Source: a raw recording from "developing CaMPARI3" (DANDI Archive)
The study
To develop CaMPARI3, the authors expressed CaMPARI1 and candidate variants in mice with viral vectors and compared them by two-photon imaging of the living visual cortex. CaMPARI is a fluorescent calcium sensor that violet light converts permanently from green to red while calcium is high; its fluorescence also dims reversibly on binding calcium, opposite in sign to GCaMP.

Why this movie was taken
It is one of many recordings for comparing variants. Mouse phpV12-6 (P60, sex unknown) received variant 12 by retro-orbital injection of a PHP.N-capsid virus. Imaging is at 950 nm, 110 µm deep by the recording's name, during visual stimulation of unstored type and timing. Left: fluorescence, where active neurons should darken. Right: same area, fall below each pixel's 85th percentile in the clip, in noise units (1 black, 10 white), so dimming looks white. The clip lasts about 60 s at 0.4 s per frame (12 raw frames averaged, 30 Hz), smoothed in time and space; scale not recorded. It is a 172x172 px crop of a 512x512 field, with crop and excerpt placed to include the clearest local dip in the authors' traces, so not a random sample. No motion or bleaching correction; flickering mottle is noise, and movement, bleaching, stray light or vessel shadows can also show.

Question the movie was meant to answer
Does this variant's fluorescence change in visual cortex during visual stimulation, and if so where and when?

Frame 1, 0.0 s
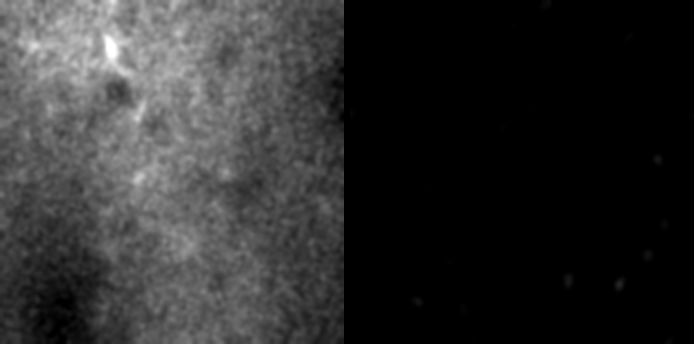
The tissue is superficial visual cortex in a living mouse, near the border of layers 1 and 2 if the 110 µm depth is right, where dendrites and axons form a dense neuropil around scattered cell bodies, glia and capillaries. Neurons here carry CaMPARI variant 12, delivered through the blood by a capsid that crosses into the brain. When visual input makes a neuron fire, calcium enters through voltage-gated channels and, at synapses, NMDA receptors. Calcium-loaded calmodulin in the sensor then binds its partner peptide and the green chromophore dims, recovering as pumps and exchangers clear the calcium. The recording asks whether that reversible dimming can be seen during vision; permanent conversion would also need violet light.

At the start, the neuropil gives diffuse sensor fluorescence, with a few bright, elongated fragments that are probably strongly expressing processes. The small round dark spot beside the brightest one could be an unlabelled soma, a nucleus or a capillary in cross-section, and the broad dark area is possibly a vessel's shadow. The dimming map is almost empty, with only faint scattered specks, so most of the tissue sits near its bright, low-calcium level for this clip. Bleaching could also make early frames look brightest, so this is not proof of quiet neurons.

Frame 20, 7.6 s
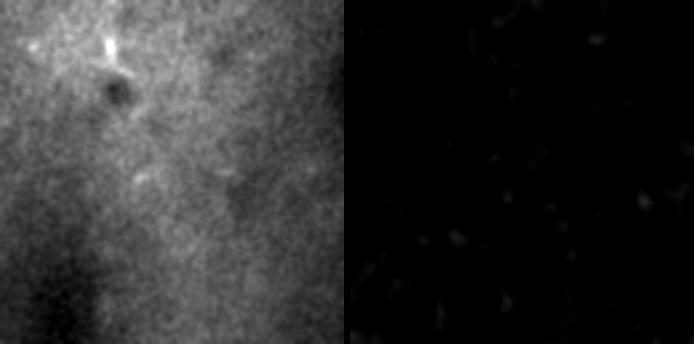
The neuropil dims together and recovers twice in these 7.6 s, on top of a slow overall fall, while no single neuron or patch shows a convincing dip. Average fluorescence drops by about 1.8% to 1.6–2.0 s, mostly returns by 4.0 s and dips by about 0.9% again at 6.8 s. Nearly every part of the tissue takes part. Many fine dendrites and axons taking up calcium together, from a shared visual or arousal-related input, could do this, and so could more light absorbed by blood. The dimming map scarcely registers either dip, because even the dimmed level stays close to the bright reference it uses.

The faint specks in that map turn up in different places from one moment to the next, as noise would. A firing cell would more likely darken as one connected soma or dendrite and stay dark for a second or more, because calcium must be cleared and then leave the sensor. Single spikes or small synaptic entries could still be hidden. The round dark spot beneath the bright process stays dark throughout, which favours structure, such as an unlabelled soma, a nucleus or a capillary. The thin process beside it flickers no more than photon noise allows, so neither calcium nor movement is needed to explain it.

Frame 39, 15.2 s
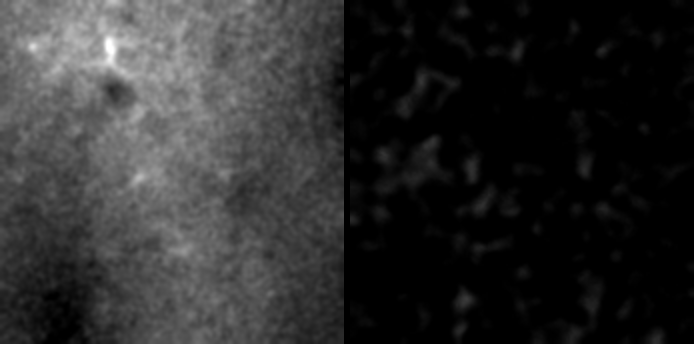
The neuropil dims briefly across the whole field, more deeply than in the small shared dips before. Average fluorescence starts to fall at about 11.6 s, is 2.2% down at 12.8 s, has half recovered by 13.6 s and is level again by 14.4 s. Many dendrites and axons taking up calcium together, from a shared visual input or an arousal-related volley, and then clearing it would give such a dip. Because each spot of neuropil pools many fine processes, synchrony could dim it without any single soma standing out, and none does.

Blood is the main rival. In mouse visual cortex, plain GFP also dims when gratings appear, and its changes follow vessel dilation (PMC12119086), although a fall and recovery within 3 s would be quick for vessels. Movement is less likely here: the tissue stays within about 0.3 of a raw pixel sideways, and the dark spot and bright process change shape no more than noise would make them. Bleaching would not recover like this. Without stimulus times, a visual response cannot be claimed.

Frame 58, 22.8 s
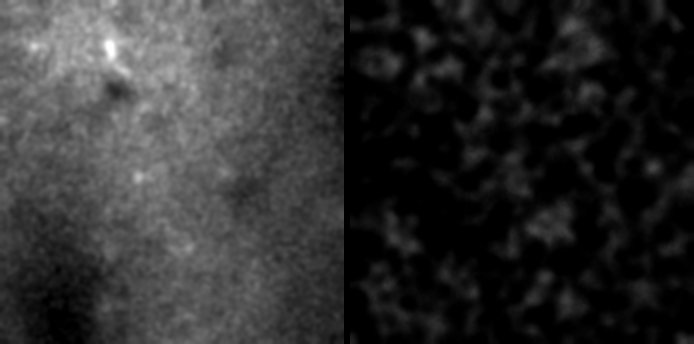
The neuropil holds steady after the previous dip and then dims again together, with no soma standing out. Average fluorescence changes little until about 19.6 s, falls by about 1% to 21.2–21.6 s and is easing back by 22.8 s. In the dimming map this appears as a loose mesh that rearranges from moment to moment, as expected when a small shared fall lets noise show through, rather than the same dendrites dimming in turn. A modest rise in calcium across many processes, from visual drive or arousal, would fit. Widening vessels absorbing more light could look the same, and slow bleaching lies beneath both.

The tissue itself does not measurably move: apparent flattening and rounding of the dark spot stay within noise. The same holds for a compact patch at 17.6 s and one right of centre at 21.6–22.8 s. Still neuropil with this much noise would produce such patches by chance, so neither is evidence for a firing cell.

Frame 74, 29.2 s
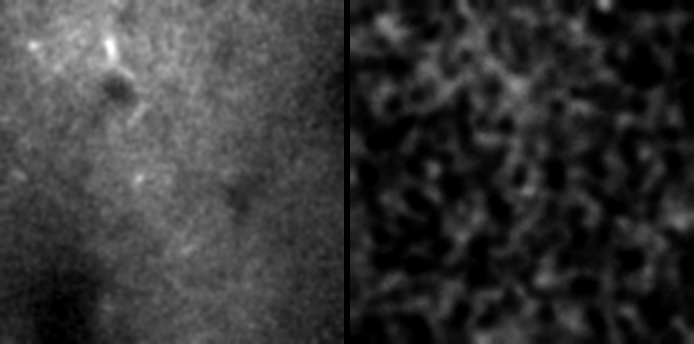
The neuropil takes another shared step down and then mostly holds. Average fluorescence falls by about 1.3% between 23.2 and 25.2 s, stays nearly level to 28.8 s and slips again at 29.2 s, so the tissue is now about 5% dimmer than at the start. Tonic calcium entry into many dendrites and axons could keep the sensor dim. However, much of this loss has accumulated slowly since the first second, which fits bleaching or a slow increase in absorption better. The mesh now fills the dimming map largely because the map still measures against the brighter early level.

No soma stands out. Patches right of centre and near the right edge come and go at the strength expected of noise in unchanging tissue. The dark spot and the thin process beneath it likewise vary within noise, so the step needs no depth shift to explain it.

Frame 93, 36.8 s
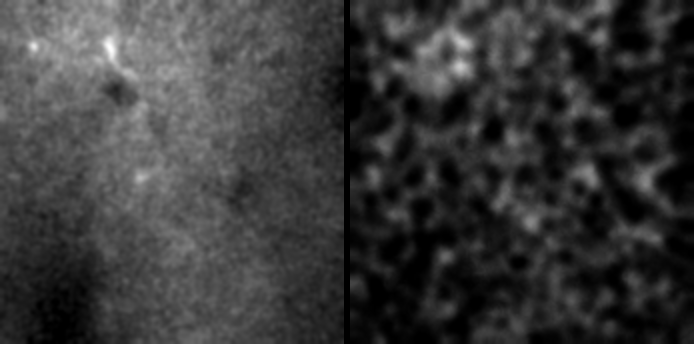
The neuropil recovers by about 1% after a trough near 29.6 s, is brightest at 32.8 s and then begins to dim again, quickly after 36.0 s. This partial recovery argues against bleaching alone. Shared calcium entry into many fine processes, later cleared, could produce it, and so could vessels widening and narrowing. The final fall, from 36.4 to 36.8 s, covers most of the tissue at once.

The patch that seems to gather beside the bright process by 36.8 s looks like a cluster of active dendrites or a cell with a darker nucleus. Measured against its surroundings, though, it dims no more than similar areas of neuropil do by chance. The mesh looks stronger there partly because brighter tissue makes the same fractional fall stand out more clearly from noise. It is not evidence for a firing soma. Sideways movement remains below about 0.3 of a raw pixel, and the dark spot below keeps its shape within noise.

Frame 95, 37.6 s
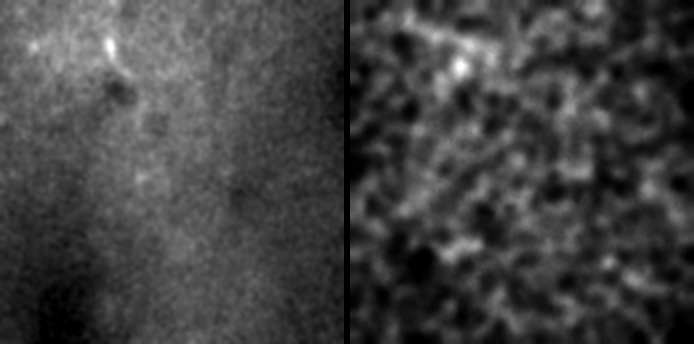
The whole neuropil is dimming quickly and together, with average fluorescence falling a further 1.1% in 0.8 s. Synchronous calcium entry into many fine processes could do this; so could a sudden change in blood absorption. No measurable movement accompanies it: the tissue keeps its position to about 0.3 of a raw pixel, and the dark spot and bright process vary only within noise.

Within this shared fall, one compact piece of tissue at the margin of the broad dark area starts to dim faster than the rest. It is about 2.6% down at 37.2 s and 5.5% at 37.6 s, although the dimming map still shows only a weak streak there. Calcium entering a soma or thick dendrite through voltage-gated channels could begin this way, but it is too early to exclude noise or a passing shadow.

The more conspicuous cluster beside the bright process, with its oblique streak and strong lower point, does not exceed the noise expected of still tissue. It supports neither firing nor refocusing.

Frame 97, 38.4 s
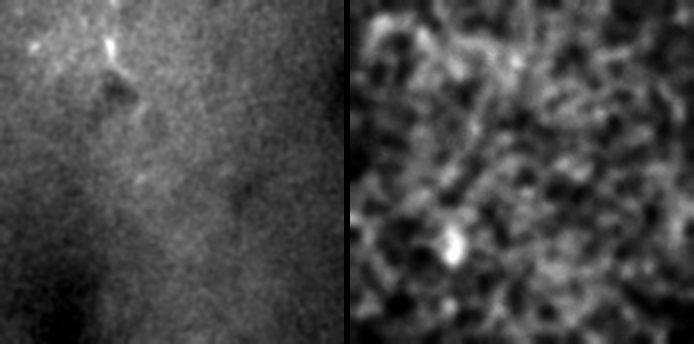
A compact piece of tissue at the margin of the broad dark area, well away from the bright process, keeps dimming and becomes the strongest local calcium candidate so far. It deepens from about 5.5% to 9.5% below its level before and forms a solid oval. The surrounding neuropil falls only about 2%, and no noise-like patch so far is as deep and as large. Calcium entering a soma or thick dendrite through voltage-gated channels could darken the sensor this locally. No cell is recognisable in a single frame, but averaging the preceding half minute reveals a faint compact body just here, and its contrast fades as the patch dims. It could be a weakly expressing cell or a process seen end-on.

Movement is a weaker rival than it looks. The margin of the dark area appears to bulge into the patch, yet above and below it stays where it was. The small bright spot and central bright spot also keep their contrast, so the plane has not generally shifted. A very local displacement is still possible. The shared dimming reaches its own lowest point at 38.4 s, so a common input or cause may underlie both.

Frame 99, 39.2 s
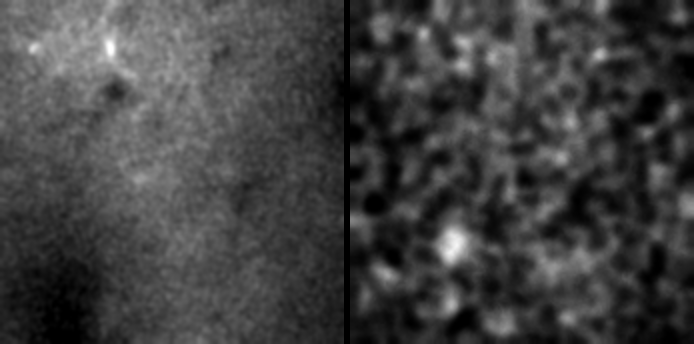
The compact patch at the margin of the broad dark area stays dim in place while the surrounding neuropil starts to recover, which strengthens it as local calcium entry. It is deepest at 38.8 s, about 9.7% down, and still 8.9% down at 39.2 s, while the field as a whole recovers from 2.2% to about 1.5% down. The descent from its first detectable fall took about 1.5–2 s, so the sensor followed a build-up over many spikes or a lasting depolarisation, or binding that lagged behind calcium, rather than an abrupt step. A decline has barely begun.

The faint body seen here in averaged frames has lost most of its contrast, whereas other bright structures keep theirs and the dark area's margin holds its position above and below. A general shift in depth therefore explains the patch poorly, though a very local displacement is not excluded. The wider dimming, now easing, may be synchronous neuropil activity or blood absorption. It bottomed out slightly earlier than the patch, so the two overlap but are not identical.

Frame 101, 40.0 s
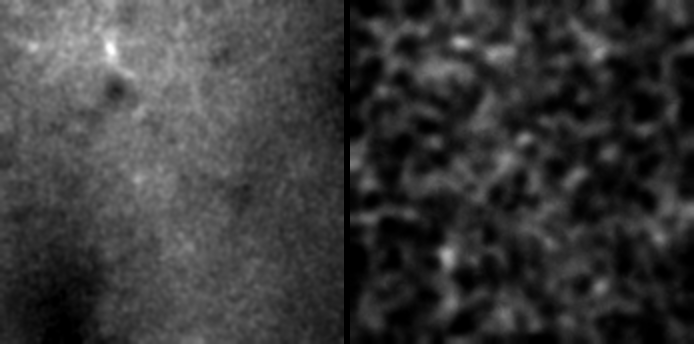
The candidate cell or dendrite at the margin of the broad dark area recovers about halfway, as a neuron would while clearing a brief calcium load. Its dimming eases from 8.9% at 39.2 s to 7.0% at 39.6 s and 4.8% at 40.0 s, although the dimming map already shows only a small remnant. The dip lasts about 2.5 s at half its depth, and its half-recovery of about 1.2 s is about as long as its fall. Purified CaMPARI1 releases calcium with a half-time near 2.4 s (0.29 per second, PMC6202339). This would be fairly quick for that parent, but release should be faster in a warm brain, and the rate of variant 12 is not known. The depth is in the range of visually driven CaMPARI1 dips in cortical somata, about 10% (PMC9871923).

The faint body there regains most of its contrast. Such recovery in place argues against bleaching or a lasting shift, but the excerpt was chosen to include such a dip. The surrounding neuropil recovers too, so a shared cause may account for part of the change. Without stimulus times, the event cannot be called visual.

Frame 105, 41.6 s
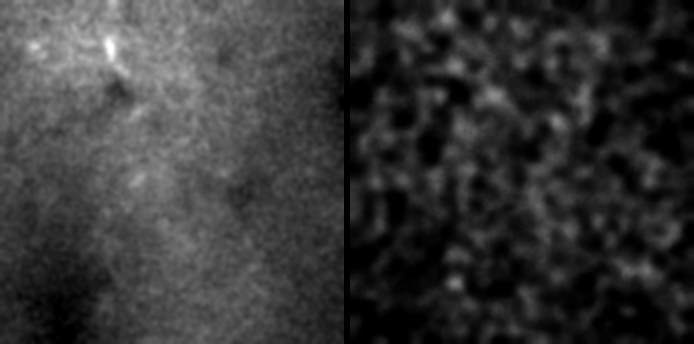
The candidate neuron or dendrite at the margin of the broad dark area finishes most of its recovery and does not fire again detectably. Its dimming falls from 4.8% at 40.0 s to about 1.7% by 40.8 s and then levels off, within its usual fluctuation. The faint body there is back to normal contrast by 40.4 s. A single calcium load of a few seconds, cleared in place, fits this course, though a very local displacement is still not excluded.

The neuropil has recovered from the shared dip as well and is steady from about 41 s. The map's faint mesh remains because overall fluorescence is about 5% lower than at the start, more like slow bleaching or absorption than fresh activity. Other local dimming, on the upper end of the bright process and beneath the dark spot, is no stronger than noise. These structures show no sign of having moved together.

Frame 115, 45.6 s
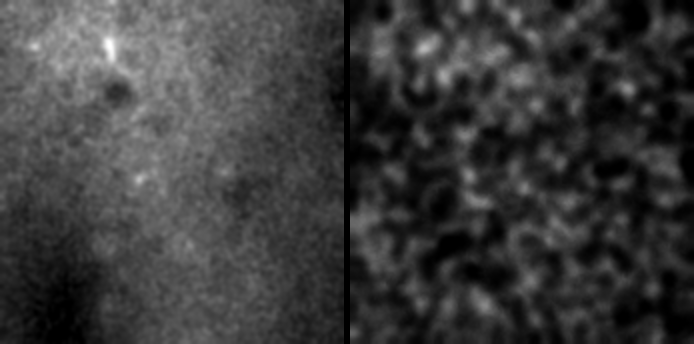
The neuropil stays level for about 2.4 s and then starts another shared fall, without any clearly active soma. Average fluorescence is flat to 44.0 s and about 0.7% lower by 45.6 s. Tissue around the bright process and tissue far from it fall by similar fractions. The map looks strongest near the process because brighter tissue rises further above noise, not because its neurons are more active. Shared calcium entry into many fine dendrites and axons could do this, as could widening vessels. Position and shape of the dark spot and bright process stay within noise, so a returning depth shift is not shown.

An oblique streak at 44.4–44.8 s has the shape of a dendrite taking up calcium, and a small spot toward the right lasts from 43.6 to 44.8 s. Neither follows a visible cell, and the spot, the stronger of the two, is no deeper than the chance patches expected in still tissue. Near the earlier candidate, no second dip is established.

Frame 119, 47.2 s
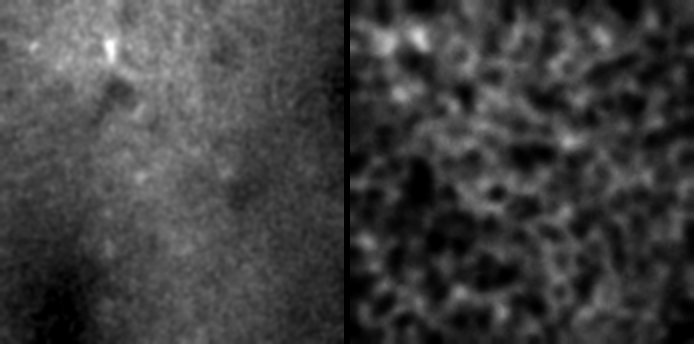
The neuropil continues its slow shared fall, reaching about 1.2% below its level at 44 s, with no soma standing out. Calcium building up in many fine dendrites and axons under sustained input could do this; vessels absorbing more light could too, with some bleaching added. The fall is similar near the bright process and far from it, so it does not point to one active group of neurons.

The strongest local dimming, between the bright process and the small bright spot to its left, starts as a point and then splits in two. A firing soma would more likely keep its outline, and this spot goes no deeper than chance patches in still tissue. The ring that seems to surround the bright process is likewise better read as noise than as calcium in cytoplasm around a nucleus. The dark spot and its neighbouring process keep their shape within noise, and the earlier candidate does not fire again.

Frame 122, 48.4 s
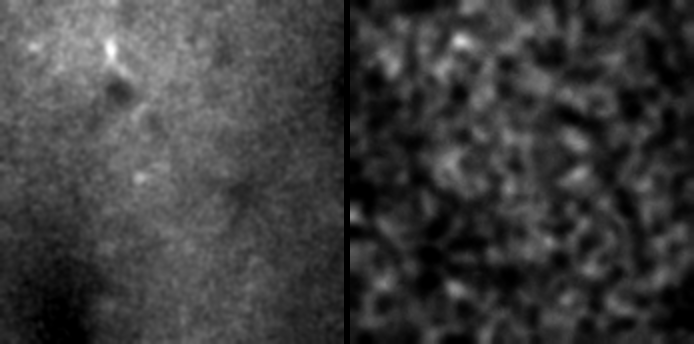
The neuropil reaches the bottom of this shared dip at about 47.6 s and brightens by about 0.3% by 48.4 s. A small, slow rise and clearing of calcium across many fine processes would fit, but a change this small could equally come from blood absorption. No soma stands out.

The pattern inside the dip reorganises from moment to moment, as noise does. The points between the bright process and the small bright spot fade, and a crescent appears left of the central bright spot. That crescent looks like cytoplasm around a nucleus, yet against its surroundings it is well within the noise of still tissue. The apparent changes in the bright process, the dark spot and the faint speck right of centre are also no larger than noise. They therefore indicate neither a firing cell nor a shift in focus.

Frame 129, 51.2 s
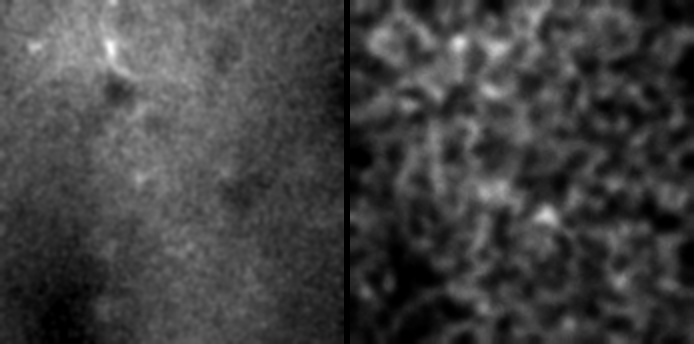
The neuropil holds nearly steady until about 50.4 s and then dims again together, by about 0.8% in 0.8 s. So quick a drop, after a slight recovery, is not what steady bleaching would give. A synchronous volley reaching many fine dendrites and axons would fit, as would a rapid change in blood absorption. The tissue does not move measurably at the time, so a depth shift is not needed.

No local event stands out from the noise. The crescent left of the central bright spot fades, but it was too weak to count as calcium clearing from a cell. A small ring near the right edge at 48.8–49.2 s resembles dimmed cytoplasm around a nucleus, and a point strengthens beside the dark area right of centre by 51.2 s. Both stay within what still tissue would show by chance, and neither has a visible soma.

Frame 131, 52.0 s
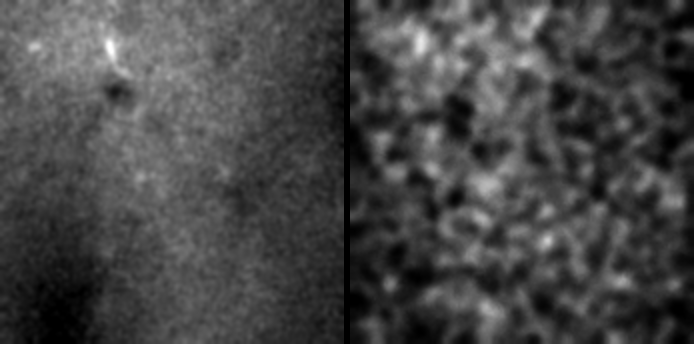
The neuropil dims further over 0.8 s, by about 0.4%, continuing the shared fall that began at about 50.4 s, again with no soma standing out. Many fine dendrites and axons taking up calcium together could do this, and so could more blood in overlying vessels. The fall is only slightly larger around the bright process than in tissue far from it, about 2.4% against 1.8% below the level at 42–44 s.

Local dimming beside the dark area right of centre and between the bright process and the small bright spot shifts about at noise level. Dimming at the lower edge of the central bright spot is no firmer. The dark spot and bright process hold their shape within noise. The tissue therefore shows a shared change without a separable local one, and nothing here requires refocusing.

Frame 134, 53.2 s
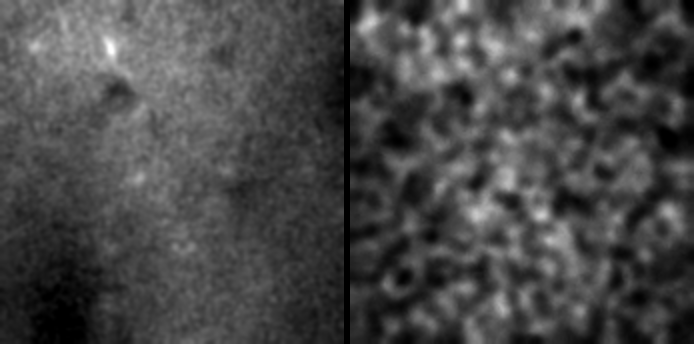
The neuropil reaches a low plateau and stays there for this 1.2 s, with no soma standing out. A sustained level of calcium in many fine processes would hold the sensor dim like this; so would dilated vessels, on top of the slow loss since the start. The plateau contrasts with the earlier sharp dip at 38.4 s, which reversed at once.

The smaller changes carry little information about cells. The spot below the central bright spot and the point between the bright process and the small bright spot break up as noise does. A thin oblique streak below and right of centre at 52.4–52.8 s could suggest a dendrite, but no process lies there and its dimming is well within noise. The dark spot and bright process keep their shape to the same limit, so a new depth shift is not supported.

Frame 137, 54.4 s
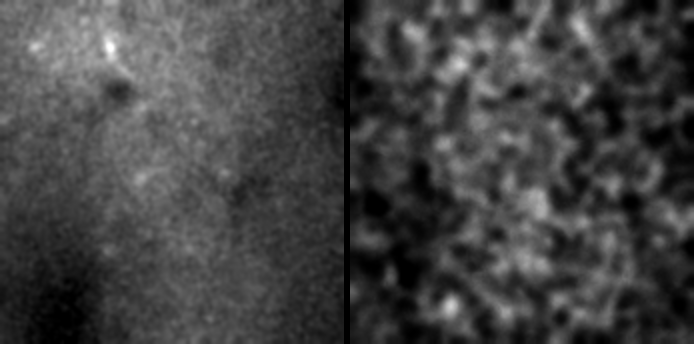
The neuropil stays at its low plateau to 53.6 s and then begins to recover together, by about 0.4% by 54.4 s. Calcium clearing from many fine dendrites and axons after sustained shared input would brighten the sensor like this, and narrowing vessels would look the same.

A compact spot near the dark area right of centre is strongest at 53.6–54.0 s and fades by 54.4 s. A dendrite or small cell clearing calcium quickly could do this, but no cell is visible there, and spots this strong arise by chance in still tissue. A pair of faint specks that fade in the lower middle also needs no calcium or focus change. The tissue does slide slightly, by about 0.3 of a raw pixel by 54.4 s, too little to account for a fall shared by the whole field. None of this can be assigned to vision.

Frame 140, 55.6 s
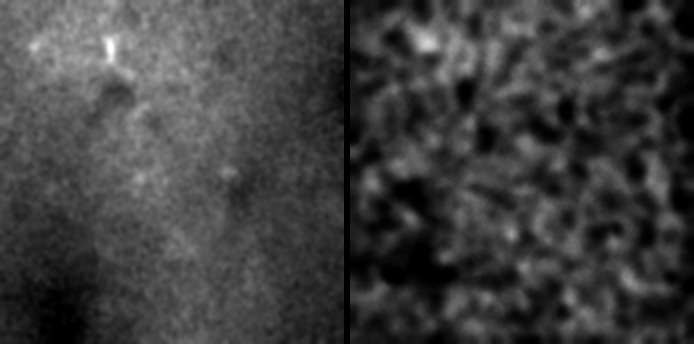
The shared neuropil dimming keeps easing and levels off by about 55.2 s, having regained about 0.9% since 53.6 s. Calcium clearing from many dendrites and axons after shared activity would brighten the sensor this way, and the recovery again argues against bleaching alone. Narrowing vessels would also fit. A return of focus is not supported, since the dark spot, bright process and curved process beneath vary no more than noise.

No firing soma is seen. The spot near the dark area right of centre disappears with the mesh. A point between the small bright spot and the bright process strengthens and holds through 55.6 s, but it is no deeper than chance patches in still tissue and no soma lies there, so it is not evidence for firing or for movement.

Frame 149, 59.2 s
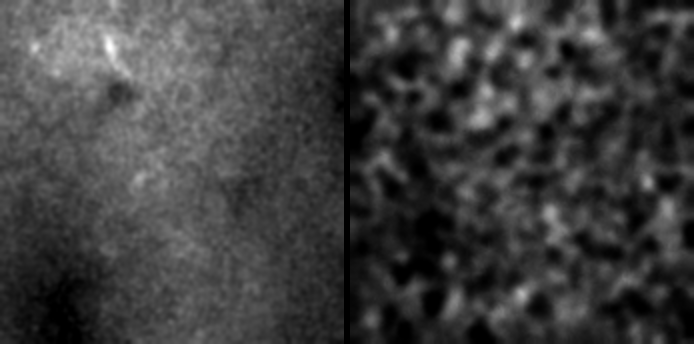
The neuropil is almost level for these 3.6 s, with no soma firing detectably and no new shared dip. Its fluorescence is about 6% lower than at the start. A low level of calcium across many fine processes could persist like this, but so slow and lasting a loss is more typical of bleaching or slowly rising absorption. The map stays filled because it compares with the brighter early tissue.

Local spots come and go without a visible cell, among them a recurring point between the small bright spot and the bright process and an oblique spot toward the right at 56.8 s. All are within the noise of still tissue. The dark spot and the processes around it keep their form to the same limit.

Overall, the dip near 38–40 s, about 2.5 s long at half depth, remains the only local event clearly above noise. Without stimulus times, neither it nor the shared dimming can be called visual.

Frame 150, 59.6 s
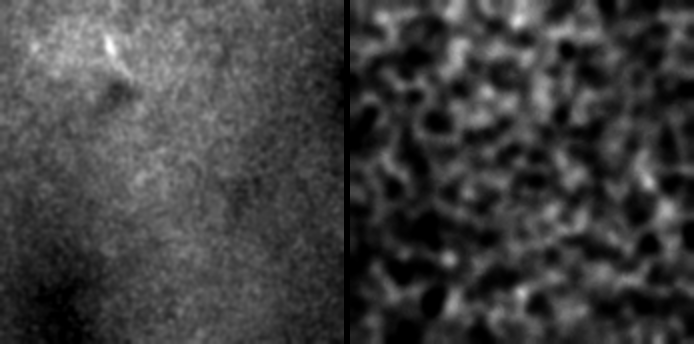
The neuropil shows no new firing event in the last 0.4 s, and its average fluorescence does not change. The sensor remains dimmer than at the start without any soma standing out, and most of the fine pattern simply rearranges, as expected when noise rides on a small, broad fall.

A spot toward the right edge lengthens into a short oblique streak, and a point right of centre weakens. Calcium in a dendrite could dim such a strip, but no matching process is visible. The final frames are also noisier, because smoothing in time has fewer neighbours to average, so new spots and a softer dark spot or bright spots are expected here without any change in calcium or focus. The recording ends with a modest loss that bleaching, blood absorption and calcium could each help explain.

